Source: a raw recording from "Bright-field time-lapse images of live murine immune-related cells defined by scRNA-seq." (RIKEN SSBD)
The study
The depositors filmed single live mouse cells in bright field (Nikon Ti2-E, 20x objective), then isolated each with an automated cell picker and profiled it by single-cell RNA sequencing, which gave its type. One set covers three cell lines (T cell, leukemia, hematopoietic progenitor); the other covers primary blood CD4+ T, CD8+ T and B cells.

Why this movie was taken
It is one of many recordings in a collection pairing label-free images with sequencing-defined cell type, and was not chosen for any event. The centred cell was typed as the hematopoietic progenitor line; the three lines were imaged as a mixture (inferred from the file name). Single greyscale panel, one focal plane, no fluorescent marker: brightness is optical contrast and depends on focus. 30 frames, 1 min apart, 0 to 29 min. The field is 32 x 32 µm, enlarged 4x from 100 x 100 px (0.08 µm per pixel as shown, true sampling 0.32 µm), with fixed contrast and no averaging. The crop appears re-centred on the cell in each frame (inferred), so travel cannot be measured and surrounding objects may shift. No treatment, stimulus or control is recorded; medium, temperature and substrate are unknown.

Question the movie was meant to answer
What do the shape, outline and internal texture of this cell look like in bright field over 29 min, and what, if anything, changes?

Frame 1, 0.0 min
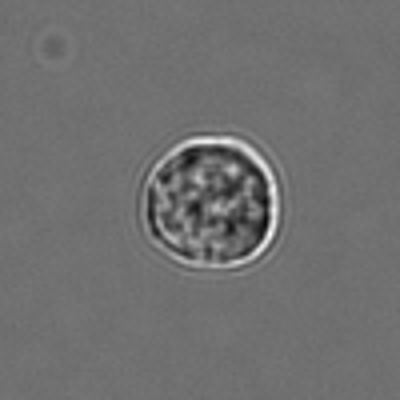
This is a single mouse hematopoietic progenitor cell from a cultured line, identified by sequencing after filming. Progenitor lines generally grow in suspension and divide repeatedly, with a large nucleus in a thin layer of cytoplasm packed with ribosomes, mitochondria and vesicles. Beneath the membrane, an actomyosin cortex under tension pulls an unattached cell towards a sphere. Local weakening of that cortex permits blebs, while directed actin assembly pushes out protrusions. With no stimulus recorded, the movie follows the cell's own behaviour: whether it holds its shape, polarises, divides or deteriorates over 29 min, and how its organelles shift.

At the start the cell is rounded, about 10 µm across, with a continuous smooth edge and no bleb, uropod or lamellipod. Slight flattening on some sides suggests that cortical tension or contact with the substrate is not perfectly even. The interior is coarsely mottled throughout, as expected where organelles and nuclear structures differ in refractive index, but no nuclear boundary can be traced, and the grain also depends on focus. The cell is probably intact and, with no cleavage furrow, not in cytokinesis; roundness alone cannot separate a resting suspension cell from one entering mitosis, and one frame cannot prove viability.

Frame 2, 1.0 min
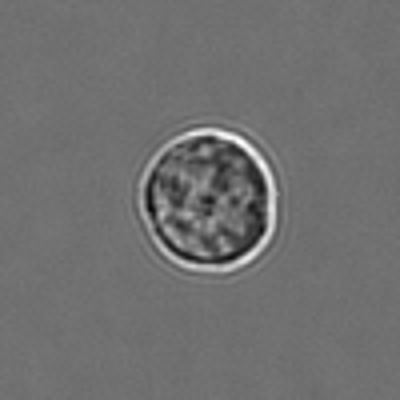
The progenitor stays rounded while its surface relaxes slightly and its contents are reshuffled. Several of the flattened sides seen at the start have curved outward, leaving one lateral side rather straight, so the flattening was not a fixed feature of the cell. Small shifts in cortical tension could do this, as could the cell rolling and showing a different profile. Its outline is about 1 µm longer along one axis, but a broader rim suggests that focus moved too, so I would not call this swelling.

Almost none of the internal patches can be matched across the minute. Vesicles and mitochondria are probably jostled by motors and by cytoplasmic fluctuations, which in other cells move organelles by micrometres within a minute; rotation or a new focal plane would also redraw the pattern. The edge remains continuous, with no bleb, protrusion or furrow, so the cell shows no sign of polarising, dividing or losing integrity.

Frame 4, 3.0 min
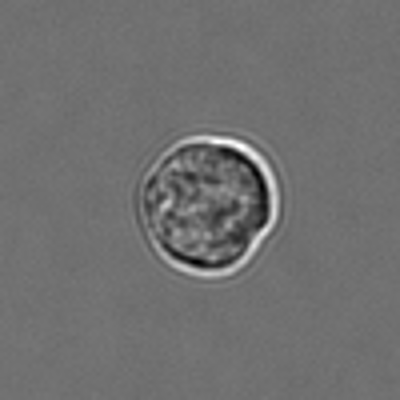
The progenitor is now breaking its round symmetry: one stretch of its surface has flattened and then turned inward. The straight lateral side seen at 1 min has bowed outward, while the neighbouring edge flattened by 2 min and became a shallow notch by 3 min. Because this deepened over successive minutes as overall size stayed much the same, it looks like a real change of shape.

Probably the actomyosin cortex is contracting more strongly at the notch, or the weaker cortex beside it is yielding to internal pressure and starting a broad bulge; the cell rolling an existing dent into profile would look similar. The side roughly opposite has also straightened, so an early cleavage furrow is possible, but the notch is one-sided and no separated chromosomes can be made out.

The contents look finer-grained, though the fainter rim on one flank suggests tilt or focus contributes. The outline stays unbroken.

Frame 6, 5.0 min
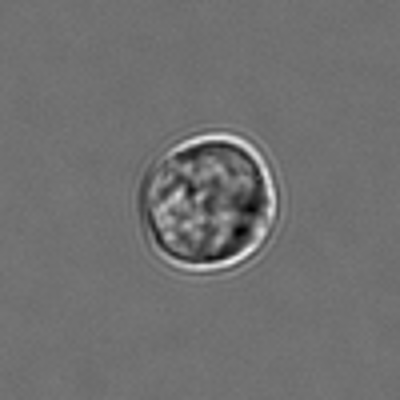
The progenitor has lost its notch from profile and returned to a rounded outline. The indentation was nearly flat by 4 min, and the same edge curves outward by 5 min, with little change in overall size. Probably the local cortical contraction relaxed and internal pressure pushed the membrane back out. This fits a transient cortical fluctuation better than an early cleavage furrow, which would normally keep deepening from more than one side.

A bright patch flanked by dark spots appeared just inside the former notch at 4 min and persists at 5 min. It could be the dent or a surface fold turned towards or away from the viewer, so rolling may have hidden the indentation rather than the cortex erasing it. Organelles or fluid-filled vesicles gathered there could look similar. The 3 min note's preference for a real shape change is therefore less secure. The interior looks coarser again, partly perhaps from focus, and the boundary remains unbroken.

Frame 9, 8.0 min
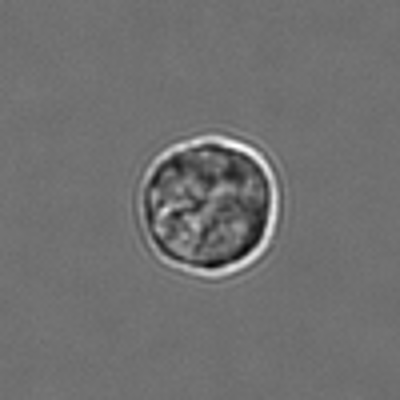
The progenitor keeps making small, short-lived changes of shape without settling on a front or rear. At 6 min the surface above the former notch flattened into a shoulder, which smoothed out by 7 min; at 8 min the outline is nearly round, with blunt angles at two opposite ends. Flattening that moves around the edge within a minute or two fits shifting cortical tension, or a slightly uneven cell rolling, better than a stable polarity or a ring tightening at the equator.

A dark band ran inward from the former notch side at 7 min, and narrow paired bright and dark lines enter from the opposite side at 8 min. These could be surface creases, clefts in the nucleus or aligned organelles; they cannot be matched as one structure. The fainter rim along one flank at 7 min and its even return suggest tilt or focus adds to the redrawing. Size is about unchanged, with no bleb or furrow.

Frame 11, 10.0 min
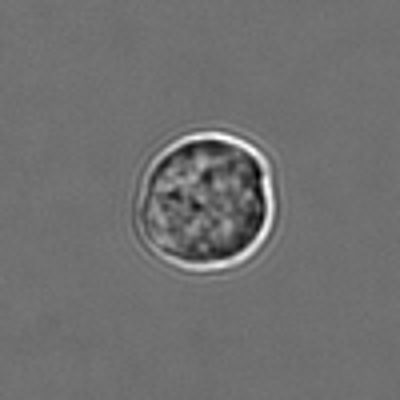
The progenitor's cortex is still remodelling its outline minute by minute, now with a low, broad bulge on one flank. By 9 min the surface had become faceted, with straight stretches meeting at blunt corners on the former notch side. By 10 min those corners have rounded off, leaving a shallow dip beneath a shoulder on that side, while the opposite flank swells outward below a slight bend in its edge.

Local contraction probably pushes cytoplasm towards wherever the cortex is weaker, so one region yields as another flattens. The swelling is too broad and shallow to call a bleb, and its fainter rim means tilt or focus may exaggerate it. The two dips lie on roughly opposite sides, but the cell has not elongated and they are too slight to call a furrow.

The paired lines seen at 8 min had gone by 9 min, arguing against a crease or cleft fixed in view. The dark spots at 10 min may be newly in focus rather than newly formed.

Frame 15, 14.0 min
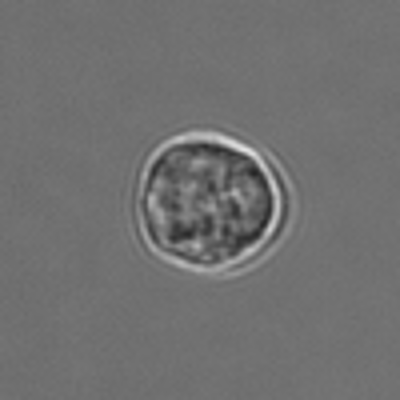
The progenitor has reversed its asymmetry: the side that was dipped at 10 min now bulges out as a broad, blunt corner. The dip filled in and the outline was nearly round by 11 to 12 min; the surface became faceted at 13 min, and by 14 min two flattened stretches meet at the bulge. Cortical contraction along those stretches probably pushes cytoplasm into a weaker region between them, although a slightly angular cell rolling would look similar. The cell is about 0.7 µm wider along this axis than at 10 min, too little to show polarisation or swelling.

A faint second contour lies about 1.5 µm outside this side at 13 and 14 min. It is probably a weak second image of the same cell and not a bleb or membrane fold, because the surrounding medium loses grain over the same minutes, as happens when two exposures are blended where neighbouring image tiles overlap.

Dark lines entering from the same side at 12 min had gone a minute later, like earlier ones, which suggests transient folds or a passing view. No paired furrow or separated chromosomes are visible.

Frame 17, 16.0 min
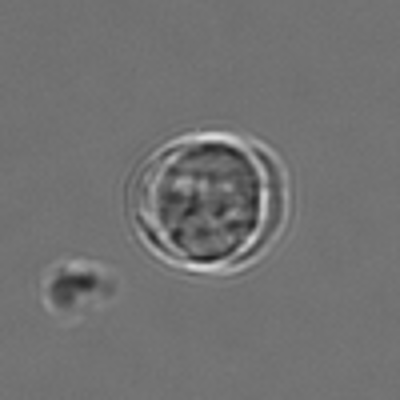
The progenitor shows no dependable change of form at 16 min, because it is almost certainly drawn twice. The faint outer contour beside the former bulge persists at 15 min and by 16 min lies about 1.8 µm outside the stronger edge, while a matching crescent opens on the opposite flank. The grain of the cell-free medium has meanwhile dropped by about a quarter, close to what averaging two exposures gives, so the margins are best read as two blended views of one cell a short distance apart. Either the cell moved between neighbouring tiles or the tiles were not perfectly aligned.

The pale crescents are therefore not good evidence for organelle-poor blebs or actin-based folds, nor does the narrower oval between them show contents pulling inward: it is simply where the two views overlap. Across the direction of the offset, where doubling adds almost nothing, the cell still measures about 10.3 µm, so swelling with membrane damage is not supported, and nothing suggests division. Superimposed views also blur the mottling, so organelle movement cannot be judged here.

A small irregular body, perhaps a cell fragment, has come into view nearby without touching the cell; its origin was not seen.

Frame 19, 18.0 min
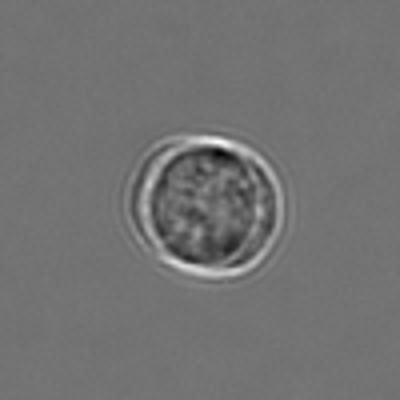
The progenitor is still a single cell seen as two overlapping images, now of roughly equal weight. Both side crescents narrow and even out at 17 min; by 18 min the stronger edge lies inside on one flank and outside on the other, because the displaced image has overtaken the first. Joining strong edge to strong and faint to faint gives two offset circles about 1.6 µm apart, each about 10 to 11 µm wide, the size of the whole cell. At 17 min some of the internal mottling appears to repeat along the same direction, and the medium around the cell remains about a quarter less grainy than at the start.

Two lobes, a stacked doublet or a division seen along its axis would not smooth the empty medium, and equal daughters would typically each be about a fifth narrower than the parent. The overall span of about 12 µm therefore includes the offset between views and does not show growth. What can be said of the cell itself is limited: it remains rounded, measures about 10.5 µm across the offset, and shows no furrow. The finer mottling is what superimposing two patterns would produce and cannot be taken as reorganisation of the contents.

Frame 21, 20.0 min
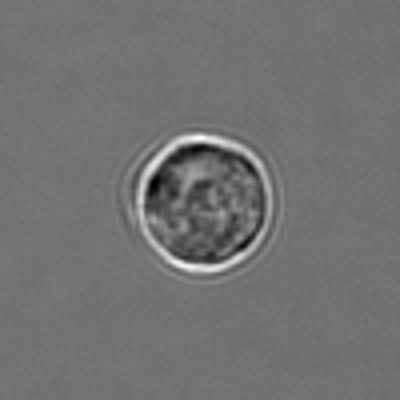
The progenitor is again seen as an almost single, rounded profile, about 10.5 µm across, and the narrower span does not mean that it has contracted. The wider span at 18 min came from two displaced images of the same cell. At 19 min they are still about 1.9 µm apart and the first image has become the weaker; by 20 min the inner contour beside the former bulge has gone, leaving one nearly continuous rim and a faint arc outside the opposite flank. The grain of the medium is returning as one exposure comes to dominate. Blebs pulled in by a reassembling cortex, or stacked cells coming into line, would not change the empty medium, so neither is needed here.

The lower edge looked angular at 19 min, but it ran nearly along the direction of doubling, so that corner may be partly produced by the overlap. At 20 min the edge is rounded, apart from a slightly straight upper stretch on the side with the arc, so cortical tension is probably close to even.

A pale central patch above a dark spot at 19 min gives way to a curved pale band by 20 min. It could be a surface fold, nuclear cleft or group of organelles, although the earlier pattern still contained two views. Division and membrane damage are not evident.

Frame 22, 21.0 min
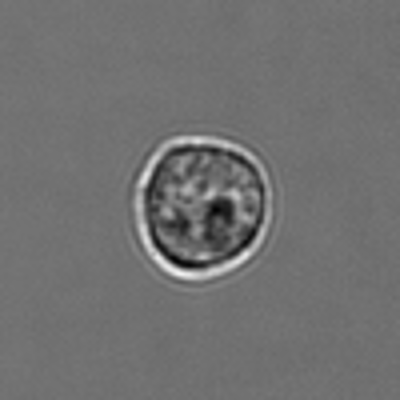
The progenitor holds its single, rounded form, with one continuous rim. The faint arc outside the flank opposite the former bulge is no longer separate, as expected now that one view of the cell strongly dominates, so its loss does not report a bleb or fold being drawn in. A slight bend remains on that flank, and the opposite lower side has straightened beside a rounder end. Tension is therefore probably still uneven, although a slightly angular cell rolling would look similar. The cell measures about 0.4 µm longer on one axis, but its broader rim points to a focus change, so this is not evidence of swelling.

Inside, a dark hook-shaped structure about 2 µm across, capped by pale patches, now stands out beside a smaller dark patch. It could be a nuclear fold, clustered organelles or a surface dent seen face-on. It may be the curved band from 20 min displaced by rolling, but the match is uncertain. Condensed chromatin cannot be identified without a DNA marker, and no furrow is visible.

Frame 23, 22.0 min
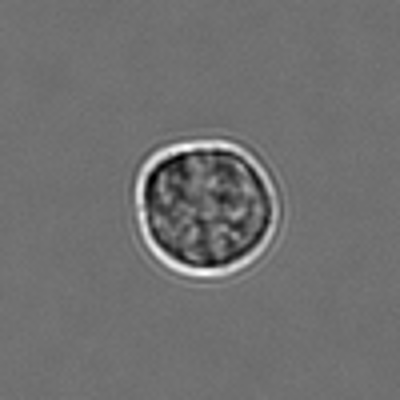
The progenitor keeps its overall size but redistributes its shape: the axis that was longer at 21 min is now the shorter one, with the two differing by only about 0.5 µm. The bend on the flank opposite the former bulge has smoothed into a curve and the straightened lower side across from it has rounded, while the surface just above that side has flattened, leaving a blunt corner between them. Cortical tension probably shifted to the neighbouring region, although a slightly uneven cell rolling would do the same. The rim is single and continuous, and the medium has regained its normal grain, so this is once more an undoubled view of one cell and its outline can be trusted again.

The dark hook has dispersed into even, coarse mottling, with only a small dark spot near its former place. A surface dent, organelle cluster or nuclear fold turning out of view fits this better than a fixed dense mass, but rolling or focus could hide one. A short dark band enters from the lower edge without notching it, so it is no furrow.

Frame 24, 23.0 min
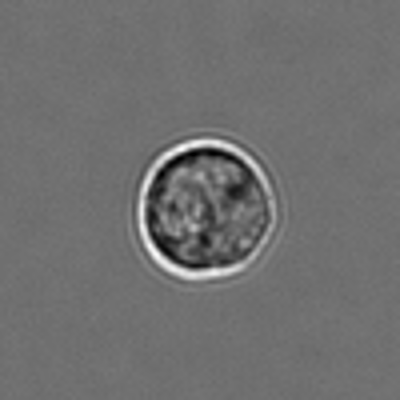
The progenitor's cortex keeps remodelling without settling into a lasting front or rear. The lower side that rounded at 22 min has straightened again, sharpening the blunt corner above it, while the opposite upper surface has become smoothly curved. Probably the cortex contracts along the straightened stretch and displaces cytoplasm elsewhere, so the rest rounds up. The longer and shorter axes have swapped again by about 0.5 µm, so there is no clear swelling or shrinkage. The rim thins and fades around the corner, which suggests that this side tilted or lies at another height, and rolling could produce the same profile.

Inside, a dark spot about 1.5 µm across stands out on the upper part of the corner side. It may be the smaller spot from 22 min, shifted by about 1 µm, but organelles gathering, a surface dent or a focus change could all make it. The dark band at the lower edge has given way to a separate spot. The nearby edge is only slightly flattened, so there is still no sign of a furrow.

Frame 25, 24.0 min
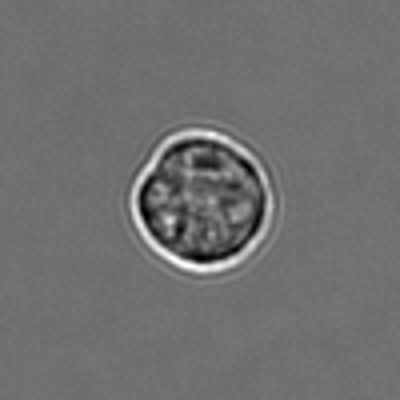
The progenitor's cortex has shifted its deformation to the opposite side of the cell. The lower side that was straight at 23 min is more rounded and its corner has softened, while the smooth surface across from it has folded into a shallow, obtuse notch. The notch sets off a broad cap, whose other shoulder is only slightly flattened. Cortical contraction probably indents this edge while weaker cortex on either side yields outward, although rolling could bring an existing dent into profile. Overall size is about unchanged, and the more even rim around the former corner suggests that tilt or focus also changed.

A dark bar about 2 µm long now lies in the cap, above a pale line running partway across its base. It may be a crease continuing inward from the notch, or clustered organelles; it cannot be matched with confidence to the spot at 23 min. An early furrow is possible, but the notch is one-sided, like the transient one at 3 min.

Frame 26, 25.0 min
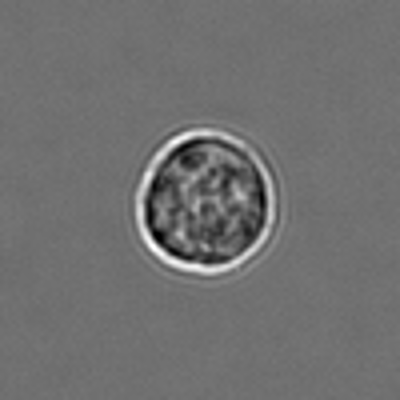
The progenitor has smoothed out its notch within a minute: the indented edge is now only slightly flattened, and the cap beyond it has merged into a rounded outline of about the same size. Probably the local cortical contraction relaxed and internal pressure pushed the membrane outward, although rolling could have carried the dent out of profile. Like the 3 min notch, it failed to deepen, which weakens the early-furrow reading at 24 min. A very small kink now marks the lower edge, and the side next to it has straightened, so tension is probably still uneven.

The dark bar in the cap has given way to an oval patch, also about 2 µm long, lying about 1 µm nearer the former notch. It may be the same organelle cluster or surface fold carried round by a slight roll, but the pale line beneath it has gone and most surrounding mottling cannot be matched, so identity is uncertain. The boundary remains continuous, with no bleb.

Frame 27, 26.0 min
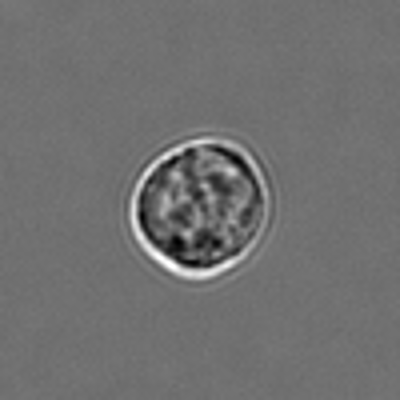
The progenitor's cortex now pushes one end out as a low, blunt cap about 5 µm wide, with its lower surface flattened on both sides of it. The side already straight at 25 min now bends slightly inward, and the opposite lower side has flattened too, while the small kink between them has been lost in the cap's curve. Probably contraction along both stretches displaces cytoplasm into the weaker cortex between them, much as at 14 min, although an angular cell rolling would look similar. Overall size barely changes. The indentations are now paired, but they are very shallow and set off only a small end region, so a cleavage furrow is unlikely.

Two dark patches, about 1.5 to 2 µm across, now lie just inside the cap's base. They could be folds linked to the flattened sides or clustered organelles. The oval patch has gone, and the fainter rim on one flank suggests that tilt or focus changed as well.

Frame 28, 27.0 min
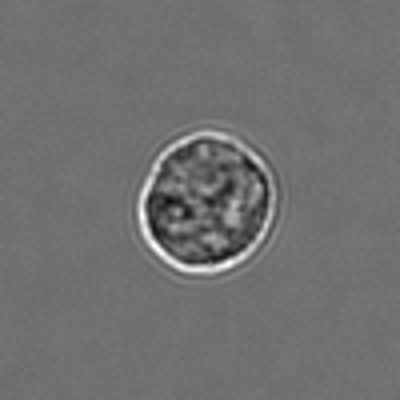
The progenitor has moved its deformation to the opposite end of the cell within a minute. The low cap has merged into a smoothly rounded end, while a shallow notch on one upper flank and a flattened stretch across from it now set off a broader cap, roughly 7 to 8 µm wide. Probably the cortex relaxed beside the old cap and contracted at these new sites, letting the surface between them yield outward; a slightly angular cell rolling could look similar. Overall size is about unchanged and the cell has not elongated, so these slight, unequal indentations do not make a convincing furrow. The loss of the 26 min pair also argues against that pair having marked a division plane.

The two dark patches at the old cap's base have gone, as expected for transient folds or organelles leaving focus. A dark, broken ring around a small bright spot now lies inside the flank below the notch. It could be a vesicle, a surface dent or clustered organelles, and it cannot be traced back to the earlier patches.

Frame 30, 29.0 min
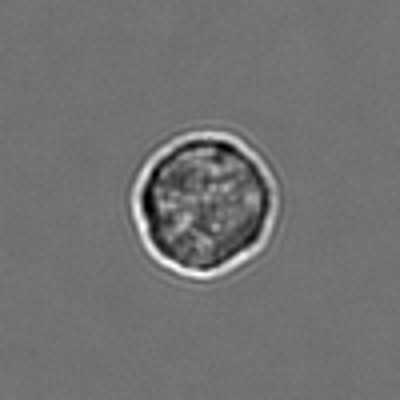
The progenitor again relaxes one deformation and forms others, ending faceted but intact. By 28 min the notch has smoothed out, while a blunt corner bulges on the flank across from it. By 29 min the edge below that corner bends slightly inward, with a small kink on the opposite flank, and the end between them narrows much as at 26 min. Contraction probably recurs in patches around the cortex, although an angular cell rolling could look similar. These indentations are shallow and unequal, and earlier ones vanished within minutes, so a furrow is unlikely.

The dark ring has gone, and the contents look finer-grained inside a thicker dark margin. The broader rim points to focus, so neither this texture nor the slightly larger profile shows reorganisation or swelling.

Over 29 min the cell shows restless shape changes without lasting polarity, visible division or clear loss of integrity. The double contours at 13 to 20 min are best explained as two blended views of this one cell and do not count among its shape changes.

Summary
This hematopoietic progenitor behaves as an unattached cell whose actomyosin cortex probably contracts in shifting patches: tension rounds the cell, local contraction dents it, and internal pressure pushes weaker regions outward. It began nearly round, 10 to 11 µm across. A notch formed by 3 min and was gone from profile by 5 min, and low bulges and flattened stretches then moved around the edge until 14 min. From 13 to 20 min a second contour accompanied the first, strongest at 16 to 19 min. It is almost certainly a second, displaced image of the same cell and not a bleb, a doublet or a division, because the empty medium around the cell lost about a quarter of its grain over the same minutes, as blending two exposures would cause. A single rim was back by 21 to 22 min. Another notch at 24 min smoothed out within a minute, and caps formed at opposite ends at 26 and 27 min. The cell ended faceted at 29 min. Rolling of an uneven cell could explain many of these changes. No lasting polarity, separated daughters or clear rupture was seen.

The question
The movie answers partly. The progenitor is rounded, with a continuous edge and a coarsely mottled interior in which no nuclear boundary can be traced (0, 8 min). Its outline changes repeatedly: notches at 3 and 24 min, a blunt bulge at 14 min and a faceted edge at 29 min. The mottling is redrawn almost every minute, so organelles cannot be followed. Size hardly changes: the cell stays close to 10.5 µm across, and the 12 µm span around 16 to 19 min includes the offset between two images. Shape and texture from 13 to 20 min should be discounted, most of all at 16 to 19 min. One focal plane cannot separate deformation from rolling or refocusing, and the finer grain and broader rim at 29 min may be optical. Nothing here is shown to be typical of progenitors: among other recordings of this line, one cell is similarly round but another carries a lasting knob-like protrusion. A leukemia-line cell filmed the same way elongates and extends processes, so lasting polarity would probably have been visible here.

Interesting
1. The progenitor indents and recovers within one to two minutes (3 to 5, 24 to 25 min). This could be pulsed cortical contraction without directed migration. In other cells such pulses recur every 60 to 200 s [PMC8982894], so one frame per minute is too slow to follow them. I am moderately sure the outline changes, less sure of the cause. Faster three-dimensional imaging of labelled myosin and membrane, with and without blebbistatin, would separate contraction from rolling.

2. The doubled outline at 13 to 20 min looks like a dramatic event but is best read as one cell recorded twice. One image fades as the other, 1.4 to 1.9 µm away, strengthens. A round cell of the same line shows a similar double rim early in its recording, with the same loss of grain. Stitching commonly blends the overlap between neighbouring tiles [PMC5504007], which is the probable source. I am confident of the blending, less sure whether the offset reflects movement between exposures or misaligned tiles. The unstitched tiles would settle it; shape classifiers trained on such cells could mistake the effect for biology.

3. Dark patches and bands 1.5 to 2 µm long come and go, some beside dents (24, 26 min). They could be surface folds, nuclear clefts or organelle clusters. Confidence is low, as focus may create them. Membrane, nuclear-envelope and mitochondrial labels imaged in stacks would test this.

